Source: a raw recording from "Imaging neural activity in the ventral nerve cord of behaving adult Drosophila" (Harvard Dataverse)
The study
The authors open the dorsal thorax of adult flies, removing flight muscle and part of the gut, to image nerve cord neurons by two-photon microscopy while the tethered fly can move its legs on an air-supported ball.

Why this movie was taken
It is one of many trials collected to assess the functional properties of Moonwalker Descending Neurons (MDNs), brain-to-nerve-cord neurons whose artificial activation in earlier work made flies walk backwards. The female expresses GCaMP6s (cyan, calcium) and tdTomato (red, activity-independent) under MDN split-GAL4; white is both. Left: x-z cross-section of the neck connective, 0.123 µm/px horizontally, depth vertical (scale unknown). Spots are cut axons, not individually identified; some may be other axons. Cyan rising relative to red reports calcium; shared shifts or changes suggest tissue motion, which is uncorrected. Frames average two scans, smoothed, at fixed contrast. Right: simultaneous infrared side view, one snapshot per frame (video 0.8-245.4 s, otherwise black); yellow tint marks movement. Steps and walking direction are not resolved. 300 frames, 0.821 s apart, 0-245.4 s. Air puffs at 185.2, 192.7 and 194.4 s; otherwise behaviour is spontaneous. There is no control group.

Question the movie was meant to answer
Does calcium in these axons change over the trial, and is any change related to the fly's movements or the puffs?

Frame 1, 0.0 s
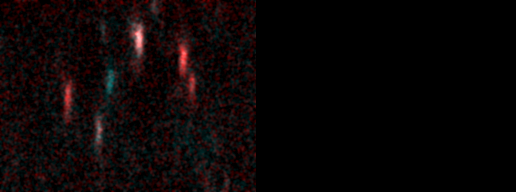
Moonwalker Descending Neurons carry commands from the brain to the nerve cord circuits that drive the legs, and here their axons are caught in cross-section as they pass through the neck connective. In other work there are two MDNs per brain hemisphere, and artificially activating them makes flies walk backwards; this trial asks whether their calcium changes during spontaneous movement or after air puffs. When an axon fires, calcium enters through voltage-gated channels and GCaMP6s brightens, while tdTomato stays independent of activity. GCaMP6s is slow, so it can report bouts of firing but not single spikes.

About six axon profiles stand out, more than four MDNs would supply, so some probably belong to other neurons in the driver line. They start with very different reporter balances: the two neighbours on one side and the outermost axon on the other are dominated by tdTomato, the most dorsal bright axon and a dimmer, deeper one carry both reporters, and one between them shows almost only GCaMP6s. Low resting calcium could explain the first group, but unequal expression of the two reporters could too, so a single frame cannot rank their activity. Only later changes within each axon can. The fly's behaviour is not yet visible.

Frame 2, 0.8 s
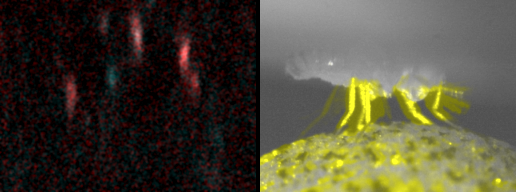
The fly is active as the video begins: several legs and the ball surface carry the movement tint, so the legs are probably turning the ball, although neither steps nor direction can be read. Its nerve cord appears to be moving too. The axon profiles shift and tilt, the deeper axon that carried both reporters almost disappears, and the most dorsal bright axon dims in both. GCaMP6s and tdTomato falling together is best explained by axons sliding partly out of the imaging plane, probably because leg and body movements tug on the connective.

A faint profile beside the dorsal bright axon is now slightly clearer in both reporters, which also fits tissue displacement. The dorsal axon keeps its reporter balance as it dims. The two neighbours and the outermost axon on the other side are at most slightly paler, and one noisy step during motion cannot establish calcium changes. No axon shows a clear GCaMP6s rise, so movement alone is not yet tied to MDN activity, and no puff has been given.

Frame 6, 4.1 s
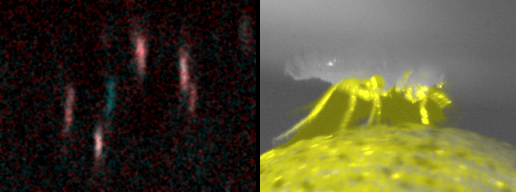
The fly keeps moving its legs, and three MDN-line axons now carry more GCaMP6s relative to tdTomato, the first hint that their calcium rises during movement. It is clearest in the upper of the two neighbouring axons: tdTomato-dominated at 0.8 s, its GCaMP6s share roughly doubles by 1.6 s and stays raised through 4.1 s. The lower neighbour and the outermost axon on the other side rise less, while the dorsal axon keeps its balance. Fixed expression differences cannot shift a ratio within seconds, and tissue motion should not spare the dorsal axon, so firing that opens calcium channels is a plausible cause. The rise is small, however, and the profiles keep shifting and tilting.

The deeper axon returns by 1.6 s with both reporters together, supporting the earlier idea that it had slipped out of the plane. The axon showing almost only GCaMP6s has no obvious lasting rise. Leg posture changes in every snapshot and the ball surface is streaked at 4.1 s, so it is probably turning fast, but the ratio shift came earlier and does not track that movement. No puff has occurred, so any activity is spontaneous.

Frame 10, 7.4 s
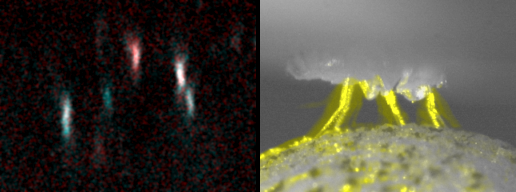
Three axons now show a clear calcium rise, the strongest sign of firing so far. Both neighbouring axons and the outermost one on the other side were tdTomato-dominated through 5.7 and 6.6 s, then gained GCaMP6s together by 7.4 s, becoming nearly balanced or GCaMP6s-rich. Spikes probably opened calcium channels in all three, perhaps through shared brain input. Their low starting GCaMP6s was therefore at least partly low resting calcium.

All profiles shift slightly together, but motion cannot easily explain a selective change: the dorsal axon stays tdTomato-rich, the nearly GCaMP6s-only one does not clearly rise, and the deeper one fades in both reporters, as when it left the plane before. These three may belong to other cell types or simply not be recruited. The small rise seen by 4.1 s had largely ebbed by 5.7 s; it appeared in the same three axons, so it may have been a weaker episode of the same activity.

The rise comes as ball movement wanes while the legs still move, perhaps marking a change in walking, but direction is unreadable. No puff has occurred.

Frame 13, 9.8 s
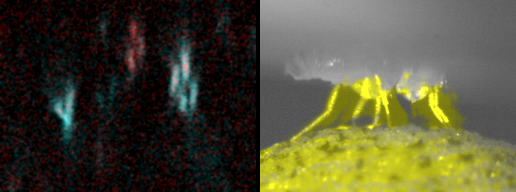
The calcium rise that began at 7.4 s builds into a sustained response in the same three axons, which strengthens the case for firing. The two neighbours and the outermost axon on the other side become strongly GCaMP6s-rich by 8.2 s and stay so at 9.0 s, while the dorsal axon remains tdTomato-rich. Recruitment on both sides of the connective probably reflects shared brain drive to a coordinated group, possibly MDNs.

The ball moves at 8.2 s, is nearly still at 9.0 s and moves vigorously at 9.8 s, so calcium does not follow ball movement moment by moment. GCaMP6s decays slowly and could bridge a brief pause, or the axons may fire around a switch between movements; walking direction is unreadable.

At 9.8 s the profiles split and dim, including the unresponsive dorsal axon, probably because the connective moved during or between the averaged scans. The three axons still look GCaMP6s-rich, so this dimming does not show that firing ended.

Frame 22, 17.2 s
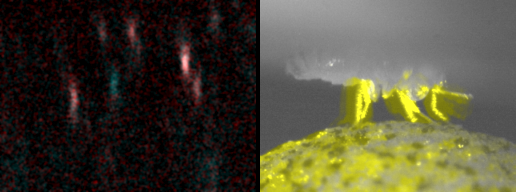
The three recruited axons end their bout together, and their calcium returns to rest. They are still GCaMP6s-rich at 11.5 s, back to clean single profiles, which supports reading the splitting at 9.8 s as motion. The two neighbours are nearly balanced by 12.3 to 13.1 s, slightly ahead of the outermost axon, and all three are tdTomato-dominated by 16.4 s. Firing probably slackened around 11 to 13 s, after which pumps and exchangers cleared calcium and the slow sensor released it, so spiking may have stopped well before the signal did.

The dorsal axon stays tdTomato-rich and the nearly GCaMP6s-only one keeps its balance, so the decline is specific to the three. The deeper axon reappears and fades again in both reporters, as expected from movement through the plane.

Leg movement continues as calcium falls, and the ball still moves at 14.8 to 17.2 s. Leg movement alone therefore does not keep these axons active; a particular action may, but walking direction cannot be read. No puff has occurred.

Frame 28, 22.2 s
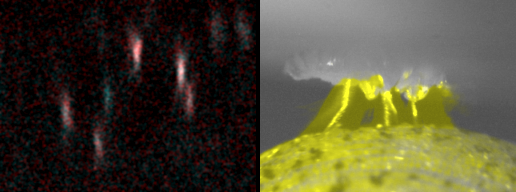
The same three axons fire again, probably in a second, weaker bout, which supports the idea that they share input. The two neighbours and the outermost axon on the other side stay tdTomato-dominated through 18.9 s. By 20.5 s all three have gained GCaMP6s, most clearly the upper neighbour and the outermost axon. They become roughly balanced rather than strongly GCaMP6s-rich as at 8 to 9 s, suggesting fewer spikes, and drift slightly back toward tdTomato by 22.2 s. The dorsal axon remains tdTomato-rich even as its profile splits and merges, so motion alone is a poor explanation. The deeper axon returns in both reporters at 22.2 s as the profiles shift, again fitting entry into the plane.

The ball slows almost to a stop by 19.7 s, then moves again as calcium rises. The most vigorous movement, at 22.2 s, brings no further calcium gain. These axons may therefore mark a transition or a particular action rather than speed, but two bouts cannot settle this.

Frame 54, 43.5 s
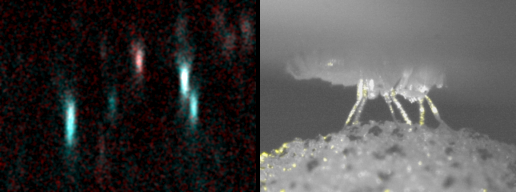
The three recruited axons fire in a third and very strong bout, and their calcium begins to climb just before the fly stops. The second bout is over by 25.4 s: both neighbours and the outermost axon on the other side return to tdTomato-dominated and stay low through 36.1 s, while the legs and ball keep moving hard. At 40.2 s they are still low, apart from a slight paling of the upper neighbour. The upper neighbour and outermost axon gain GCaMP6s by 41.0 s while the ball still turns vigorously, the lower neighbour joins at 41.9 s as the ball slows, and all three are strongly raised by 42.7 s with the legs still moving. By 43.5 s they are intensely GCaMP6s-rich, the legs stand planted and the ball is almost still.

The dorsal axon stays tdTomato-rich and the nearly GCaMP6s-only one shows no clear rise, so motion cannot explain this selective change. The deeper axon again comes and goes in both reporters.

Walking vigorously is therefore not enough to drive these axons. The firing probably precedes the halt and so is not merely a consequence of standing; it could help switch or stop walking. A brief backward step could also fit. No puff has occurred.

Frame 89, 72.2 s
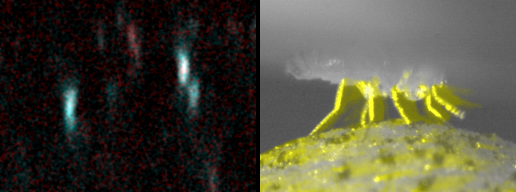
The three recruited axons hold their calcium high for over 20 s while the fly stands, so their firing is probably sustained rather than a brief burst at a transition. From 43.5 to 70.6 s the legs keep almost the same stance, with only slight shifts, and the ball hardly moves, yet both neighbours and the outermost axon stay strongly GCaMP6s-rich. The lower neighbour's signal eases by about a quarter; the upper one sits at the display ceiling, so any easing there is hidden. GCaMP6s decays within seconds, so the brief backward step suggested at 43.5 s cannot explain this plateau; continued input is needed. The dorsal axon remains tdTomato-rich.

These axons may therefore signal standing, bracing or another state in which the legs are loaded, though one long pause cannot show whether they cause it.

At 71.4 s the legs and ball start moving, and by 72.2 s the connective shifts. The lower neighbour dims, but it loses GCaMP6s and tdTomato together, so displacement explains the dimming and calcium has not yet measurably fallen in any of the three. Lingering sensor signal could hide an end to firing this recent. No puff has occurred.

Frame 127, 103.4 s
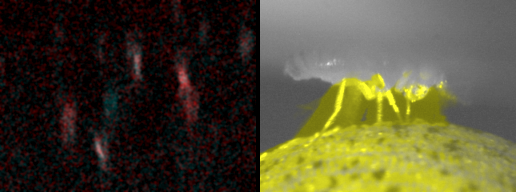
The three recruited axons shut down after the fly resumes moving, then show a weak, brief rise while it is still moving hard. Both neighbours and the outermost axon on the other side begin losing GCaMP6s by 73.9 s, about 2 s after movement starts, and most of it is gone by 77.1 s. They are tdTomato-dominated by 82.9 s, while tdTomato keeps marking the axons, so they have not simply left the plane. The delay fits firing that stopped near the onset of movement, followed by calcium clearance and slow sensor decay.

The axons stay low to about 94 s through active leg movement, and a slowing of the ball at 87.8 s brings no rise, so a brief slowing may not suffice.

From about 96 to 100 s all three gain GCaMP6s relative to tdTomato: more than twofold in the upper neighbour, about twofold in the outermost axon and less in the lower neighbour. The dorsal axon keeps its balance, and the change lasts several frames, so a modest burst of spikes explains it better than the profile splitting caused by motion. The ball turns vigorously throughout, so weak activity does not need a stop. By 103.4 s it is over. No puff has occurred.

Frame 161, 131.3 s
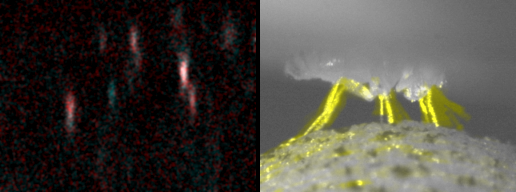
The three recruited axons stay nearly quiet through more than 20 s of active leg movement, then may be starting another bout as the fly slows. Both neighbours and the outermost axon on the other side remain tdTomato-dominated through 126.4 s, apart from a slight, unsteady GCaMP6s gain around 106 to 112 s, clearest in the upper neighbour, while the ball keeps turning. This long period strengthens the case that leg movement itself does not drive them strongly.

By 131.3 s the ball is almost still and the legs sweep much less. The upper neighbour gains GCaMP6s from 130.5 s until its core is nearly balanced, and the outermost and lower axons pale partly. The dorsal axon keeps its reporter balance, so a shared signal change is unlikely. Spikes may be admitting calcium again, probably from the input linked to earlier slowing, but the gain is small and the connective has shifted: the deeper axon, which came and went in both reporters, is now out of plane. A lasting rise would confirm firing. No puff has occurred.

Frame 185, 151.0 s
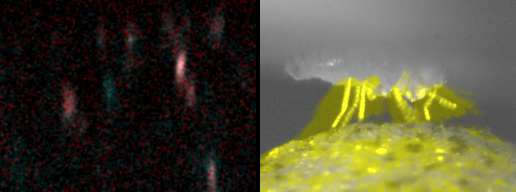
The faint rise at 131.3 s was the start of a fourth bout in the three recruited axons. Both neighbours and the outermost axon on the other side climb through 132.1 s and are strongly GCaMP6s-rich by 133.0 s, when the ball has nearly stopped, before a few more leg sweeps at 133.8 to 135.4 s. Their firing therefore probably begins as the fly settles into a stop, not only once it is still. The dorsal axon stays tdTomato-rich and the nearly GCaMP6s-only one does not rise, so the change is selective.

The fly then holds one stance from 137.9 to 146.9 s, yet calcium slips from about 139 s and falls clearly from 141.2 s. The three are near balance or slightly tdTomato-rich by 147.7 s, as legs at one end stir, and tdTomato-dominated by 151.0 s amid vigorous movement. Standing thus does not guarantee the steady plateau seen at 43 to 70 s; input probably fades before movement resumes, or firing adapts. A new deep profile below the two neighbours appears at 151.0 s in both reporters, which fits tissue displacement bringing another process into the plane. No puff has occurred.

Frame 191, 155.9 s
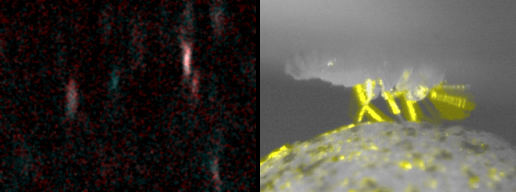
The three recruited axons settle near rest while the fly moves, and may be starting another bout as it slows. The outermost axon and lower neighbour are tdTomato-dominated through 155.1 s; the upper neighbour keeps a slightly raised GCaMP6s share, perhaps the tail of the last bout, with no lasting gain while the legs move and the ball turns. Legs at one end of the body repeatedly leave the ball and sweep the air, so some of this movement is probably reaching or grooming rather than walking.

Ball movement then weakens at 155.1 s and further by 155.9 s, although a leg still sweeps clear of the ball. In that last frame the outermost axon becomes paler and the upper neighbour's core slightly so, while the lower neighbour stays tdTomato-rich. Spikes may be admitting calcium again, as near earlier slowings, but this is one small, uneven step. The dorsal axon has faded too much to serve as a reference, and the deep profile below the neighbours dims and partly returns in both reporters, so the tissue is moving. Only a lasting rise in all three would confirm a bout. No puff has occurred.

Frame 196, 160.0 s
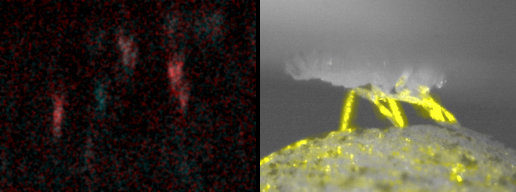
The three recruited axons return to rest as the fly keeps moving its legs, so the hint at 155.9 s was not the start of a bout. The outermost axon is tdTomato-dominated again by 156.8 s and drifts lower to 160.0 s. The upper neighbour keeps a pale core through 156.8 s, then loses it steadily by 159.2 s, and the lower neighbour never clearly gains GCaMP6s. The earlier paling was probably noise, tissue motion or a few spikes that were not sustained.

The ball moves strongly at 156.8 and 159.2 s and less between and after, while the legs change posture throughout and some still sweep clear of the ball. These brief slowings bring no lasting calcium rise, which again suggests that a momentary drop in speed is not enough.

By 160.0 s the dorsal axon reappears in both reporters, the deep profile below the neighbours vanishes and all profiles shift, best explained by displacement of the connective. The dorsal axon's reporter balance stays in its earlier range, so nothing there points to calcium entry. No puff has occurred.

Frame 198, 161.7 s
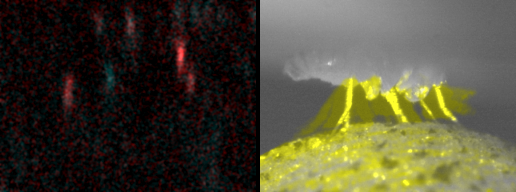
The three recruited axons stay at rest as the fly speeds up, which again shows that vigorous leg movement does not by itself drive them. Both neighbours and the outermost axon on the other side remain tdTomato-dominated at 160.9 and 161.7 s, while the legs change from a narrow stance to broad sweeps and the ball surface becomes more heavily tinted, so it is probably turning faster. Any spikes are too few to lift GCaMP6s, and with such a slow sensor, firing in this brief window could also go unseen.

The connective moves with the body: all profiles shift together sideways and dorsally, and the neighbours separate into two clear axons. The dorsal axon brightens at 160.9 s, then dims, each time in both reporters and without a clear change in balance, while the faint axon beside it comes into view. Displacement through the imaging plane explains this better than calcium entry. No puff has occurred.

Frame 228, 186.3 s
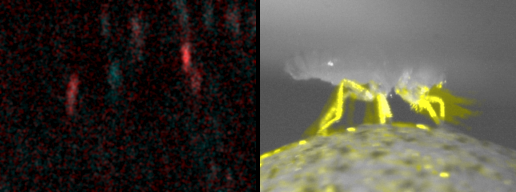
The first air puff, at 185.2 s, brings no clear calcium rise in the three recruited axons. About a second later, both neighbours and the outermost axon on the other side are still tdTomato-dominated, with unchanged reporter balance. Strong, immediate firing should already have begun to lift GCaMP6s, so the puff probably did not drive a large prompt burst, though a weak or delayed response could still emerge. The legs and ball are moving, but they were before the puff, so this movement is not clearly a reaction to it.

Before the puff, these axons sit at their lowest, steadiest calcium so far. Much of the movement now comes from legs at one end sweeping clear of the ball, which looks more like reaching or grooming than steady walking. At 168.2 to 169.1 s the fly stops almost completely, one leg still held off the ball, yet GCaMP6s does not rise; earlier bouts were already climbing as the fly settled. A stop can therefore come without this firing, and before any puff. The pause is short and the posture different, so a weak response could be missed. The dorsal axon brightens and fades in both reporters and faint dorsal profiles emerge, best explained by displacement of the connective.

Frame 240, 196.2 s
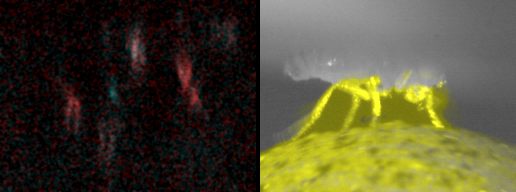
The second and third air puffs (192.7 and 194.4 s) also fail to drive a clear calcium rise in the three recruited axons, even as the fly's movement intensifies. Both neighbours and the outermost axon on the other side stay tdTomato-dominated from 186.3 to 196.2 s, which also argues against a delayed response to the first puff. At 193.7 s, one second after the second puff, both neighbours are slightly paler for a single frame, but this is far smaller than any bout and gone by 194.5 s; a few spikes or noise could explain it. By 196.2 s GCaMP6s has had 3.5 and 1.8 s to report strong firing after the later puffs. Weak or later activity remains possible.

Ball movement is uneven at first, then builds from 194.5 s, and by 196.2 s nearly all of the surface is tinted and streaked while the legs reach widely. The fly may be speeding up in response to the puffs, but air could also push the ball, and movement was already under way.

The connective is pulled along. The deeper axon flares in both reporters at 194.5 s, then blurs, and the outermost one splits. The dorsal axon flashes back in both reporters from 195.3 s, so displacement explains it best.

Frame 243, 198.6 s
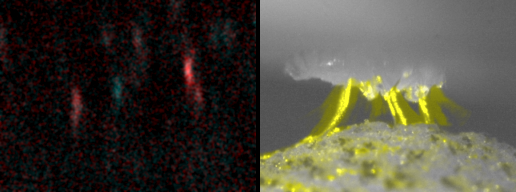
The three recruited axons stay at rest as the fly's movement ebbs after the puffs, so neither the puffs nor this slowing drives a clear calcium rise. Both neighbours and the outermost axon on the other side remain tdTomato-dominated through 198.6 s, 4.2 s after the last puff, which makes a delayed strong response less likely. The upper neighbour brightens mainly in tdTomato, probably as it settles back into the imaging plane, since tdTomato does not report activity.

The ball's movement tint roughly halves at 197.0 s, recovers a little at 197.8 s and is weaker again at 198.6 s, while the legs keep changing posture to the end. The fast turning at 196.2 s was therefore brief, whether the fly or the air caused it. As with earlier slowings while the legs kept moving, the input linked to earlier bouts probably has not engaged.

The deeper axon fades in both reporters, and the dorsal one follows by 198.6 s. Displacement of the connective explains this best.

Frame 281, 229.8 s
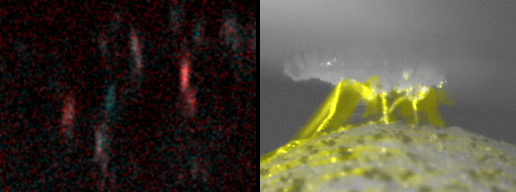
The three recruited axons stay at rest even when the fly stops for several seconds, which weakens the link between standing and their firing. From about 201.9 to 205.2 s the legs are planted and the ball is still, yet both neighbours and the outermost axon on the other side remain tdTomato-dominated throughout. More than 3 s would let GCaMP6s report strong firing, and in earlier bouts calcium was already high once the fly had settled. Stillness alone therefore does not recruit them; they probably need a particular kind of stop, posture or brain state. The shorter stop at 168 to 169 s was equally silent before any puff, so the puffs need not be the reason.

From 206.0 s the legs and ball move again, with some legs sweeping clear of the ball or rubbing together, and then strong turning through 229.0 s. The axons stay low apart from a slight GCaMP6s gain around 226.5 to 228.2 s, clearest in the upper neighbour and outermost axon and fading by 229.8 s. That could be a few spikes during movement. The dorsal and deeper axons reappear in both reporters as the profiles shift, again fitting displacement of the connective.

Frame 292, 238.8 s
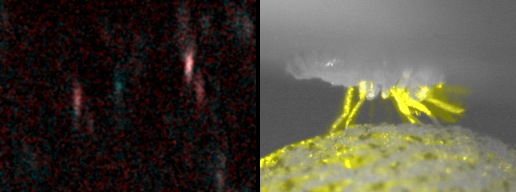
The three recruited axons show a weak calcium rise while the fly keeps moving its legs. From 231.4 s GCaMP6s climbs relative to tdTomato, reaching about twice its 229.8 s level in the upper neighbour and roughly half as much again in the outermost axon and lower neighbour. The upper neighbour stays raised to 238.8 s, while the other two fluctuate and partly fall back. All remain tdTomato-rich, so this is far below the strong bouts. Focus or motion should change both reporters together, so modest firing shared by the three is the likelier cause, though the connective is moving.

The rise begins while the ball turns strongly, at 231.4 to 233.1 s. The ball nearly stops at 234.7 s while some legs still shift, and is moving again by 235.5 s, without a further gain. Weak activity thus accompanies ongoing movement here, and a momentary halt does not convert it into a bout.

The deeper axon disappears by 231.4 s and the dorsal one fades in both reporters, while another deep profile appears on the neighbours' side, best explained by displacement of the connective.

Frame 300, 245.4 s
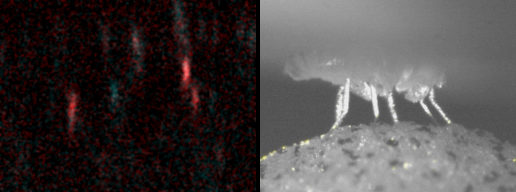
The fly stops completely, yet the three recruited axons sink back to rest, so standing alone is not what drives them. The legs and ball move strongly through 239.7 s, then from 241.3 to 245.4 s every visible leg stays planted and the ball is still. The outermost axon and lower neighbour are tdTomato-dominated throughout, and the upper neighbour loses its paler core during the stop, so its earlier weak rise did not grow into a bout. Four seconds would be enough for GCaMP6s to report strong firing.

The dorsal axon and its faint neighbour return in both reporters, best explained by the connective settling.

Across the trial, calcium does change selectively in these three axons. The four main bouts begin near slowing or stopping, but weaker rises also occur during vigorous movement, near 96 to 100 s and from 231 s, and none clearly follows a puff. Input tied to a particular action or brain state is probable. The puffs are an unlikely reason for the silent later stops, because the axons had fallen to their lowest level by about 160 s and ignored a short stop at 168 to 169 s, before the first puff at 185.2 s.

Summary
Moonwalker Descending Neurons carry brain commands through the neck connective to leg circuits in the nerve cord. When their axons spike, calcium enters and GCaMP6s brightens against the activity-independent tdTomato. Three axons, two neighbours on one side and the outermost on the other, rose and fell together in four bouts: about 7 to 15 s, a weaker one near 20 to 22 s, a third climbing from about 41 s, and a fourth from about 131 to 149 s. The third began just before the fly stopped, stayed high while it stood to 70.6 s, and decayed from 73.9 s, after movement resumed. The fourth grew as the ball slowed and faded from about 139 s, before the stance changed. Smaller shared rises came during vigorous movement, near 96 to 100 s and from 231 s. Otherwise the axons stayed low through long leg movement, through the puffs, and through stops at 168 to 169, 202 to 205 and 241 to 245 s. The dorsal and deeper axons changed in both reporters, as tissue displacement predicts.

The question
The movie answers this partly. Calcium clearly changes: the three axons become strongly GCaMP6s-rich while the dorsal axon keeps its balance, so motion is a poor explanation. The main bouts start near slowing or stopping, and vigorous movement brings at most weak rises. The relation is not fixed, because three full stops bring no rise. No clear puff response appears: the axons stay tdTomato-rich to 4.2 s after the last puff, apart from a slight one-frame paling at 193.7 s. This may not generalise; in a trial from another fly, rises accompanied all four puffs, though rises were common there. Backward walking cannot be tested because direction is unreadable, and the axons are not identified.

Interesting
First, axons on both sides of the connective are recruited together, in this trial and in another from the same fly. Shared brain input or electrical coupling could explain this; a preprint reports that gap junctions let the four MDNs fire in synchrony (PMC13001486). I am confident of the co-activation, not of its source. Imaging after removing the gap junction protein or silencing candidate inputs would test it.

Second, similar-looking stops come with high calcium (43.5 to 70.6 s) or none (168 to 169, 202 to 205 and 241 to 245 s). The puffs are an unlikely cause, since the quiet state began about 25 s before them and the same fly's other trial also holds a silent stop before its only puff. A particular action, posture or internal state may gate firing; after about 151 s many leg movements look more like reaching or grooming than walking. Confidence in any one gate is low. Many trials with leg tracking and ball rotation would separate them.

Third, the nearly GCaMP6s-only profile never clearly rises. A similar steady profile appears in trials from two other flies, so it is probably a consistent structure: another cell type, a cell with little tdTomato, or green autofluorescence. I am fairly sure it does not join the bouts, unsure why. Tracing single labelled axons to their cell bodies, and imaging flies without GCaMP6s, would distinguish these.

